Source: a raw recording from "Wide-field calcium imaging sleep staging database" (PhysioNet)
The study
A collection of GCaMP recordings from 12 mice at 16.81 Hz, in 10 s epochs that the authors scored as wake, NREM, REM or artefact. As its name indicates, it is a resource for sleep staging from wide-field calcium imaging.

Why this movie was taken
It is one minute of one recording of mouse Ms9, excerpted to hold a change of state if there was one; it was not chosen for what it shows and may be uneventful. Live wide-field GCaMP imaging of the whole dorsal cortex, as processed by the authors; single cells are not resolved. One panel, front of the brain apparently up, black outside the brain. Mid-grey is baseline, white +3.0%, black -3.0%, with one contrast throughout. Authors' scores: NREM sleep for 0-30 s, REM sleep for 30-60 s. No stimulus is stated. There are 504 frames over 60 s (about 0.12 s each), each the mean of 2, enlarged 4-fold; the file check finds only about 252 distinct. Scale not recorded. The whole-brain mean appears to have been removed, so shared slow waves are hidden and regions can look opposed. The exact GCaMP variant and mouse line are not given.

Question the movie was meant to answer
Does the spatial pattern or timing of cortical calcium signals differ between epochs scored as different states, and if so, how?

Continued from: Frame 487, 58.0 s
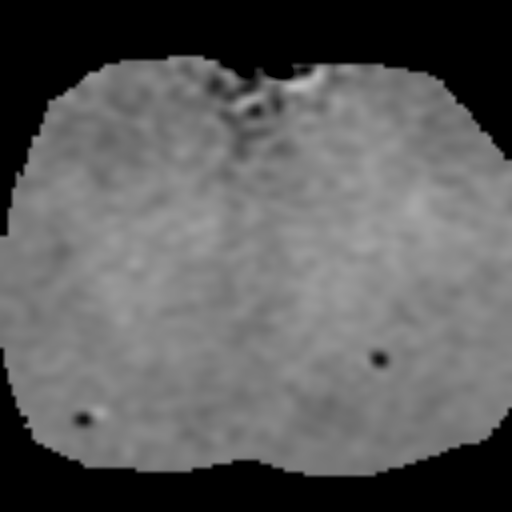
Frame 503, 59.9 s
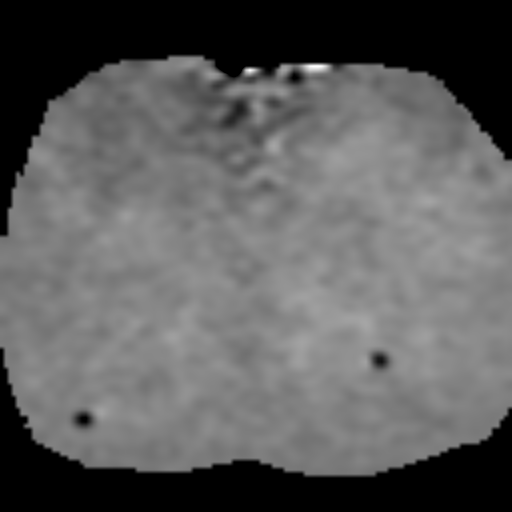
The cortex, still in scored REM, produces one more lopsided motor burst before the recording ends, and its posterior areas start to recover. In the wider-swinging hemisphere, frontal-motor cortex rises from about 0.3% above the brain-wide average at 58.0 s to about 0.75% near 58.6 s and is still about 0.4-0.5% up at 59.9 s. The opposite side rises only to 0.2% at 58.5-58.8 s and then sinks to about 0.35% below average, so callosal links probably recruit it briefly at best and the two frontal networks end far apart. Retrosplenial and visual cortex crosses from near or slightly below average to about 0.25% above it on both sides by 59.9 s, perhaps a return toward the posterior-active pattern, though mean removal could create part of it.

The frontal midline changes its bright-dark pairs in nearly every sample while the motor rise persists, so movement alone is unlikely to explain the rise.

Across this minute, early NREM showed fast front-back exchanges about once a second, and later NREM and REM showed biases lasting seconds. The REM-like pattern built up before the scored boundary and was later replaced by its opposite, so there was no fixed map or clean switch; one transition in one mouse cannot establish a state difference.

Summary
Cortical areas take turns being more or less active than the brain-wide average, usually in both hemispheres together, probably through callosal and shared thalamic input. GCaMP reports pooled calcium from many cells and their processes.

In early scored NREM (0-15 s), frontal and posterior cortex exchanged activity about once a second, with matching areas of the two hemispheres changing in the same frame. This would fit slow waves with regional timing. Slower paired lulls in medial motor and limb somatosensory cortex developed beneath it (about 9-13, 15.6-19, 21-24.5 s, and from 26 s). The exchange weakened after 20 s.

The REM-like pattern built up gradually. Retrosplenial and visual cortex rose in one hemisphere from about 26 s and on both sides by 31 s, when central cortex was over 1% low on one side. This lasted to about 39 s. In scored REM the bias then moved forward near 41 s, returned (42-46.6 s), and gave way to a frontal-lateral bias from about 47 s, with posterior cortex low at 51-58 s. Bursts in one hemisphere's motor cortex continued to the end, when posterior cortex was recovering.

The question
Partly. Early NREM showed fast front-back exchange; REM showed biases lasting seconds, with the exchange about half as strong. The posterior-active, motor-low pattern at 31-39 s matches REM in other mice (PMC9653484), and its growth before 30 s matches the rise of REM-like states reported before REM there.

The separation is not clean. The exchange had weakened before the REM score. In other recordings of this collection it was about as strong in wake as in NREM in this mouse, weaker in REM than wake in another, and already weak within NREM in a third. A strong posterior-active, motor-low episode also occurred within scored NREM in this mouse. With the mean apparently removed, 10 s scores and one transition, neither loss of shared slow waves nor a general state difference can be judged.

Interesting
1. One hemisphere's frontal-motor cortex swings further both ways, dipping more (7.4, 12.6, 23.2, 42.5-46.5 s) and later rising more (53.7-59.9 s). It does not consistently lead: across the minute the two sides showed no measurable lag. It may be more excitable, or simply better labelled or illuminated. I am fairly sure of the asymmetry, unsure of its cause. Measure swings across many recordings and mice, with bilateral electrodes.

2. Late in scored REM, motor cortex was active and posterior cortex low (51-58 s), a pattern rare in REM and common in wake and brief arousals in other mice (PMC9653484). A brief arousal or twitching inside the scored epoch is possible. Confidence is low because no body signal comes with the movie. Muscle, whisker and pupil recordings would decide it.

3. The midline and a fine branch, probably vessels, changed together and were dark relative to cortex in REM, continuously at 41-48 s. Blood-volume rise or shared calcium activity hidden by mean removal could each contribute. I am fairly sure they are vessels, unsure of the cause. Compare haemoglobin reflectance and uncorrected fluorescence, and track movement.

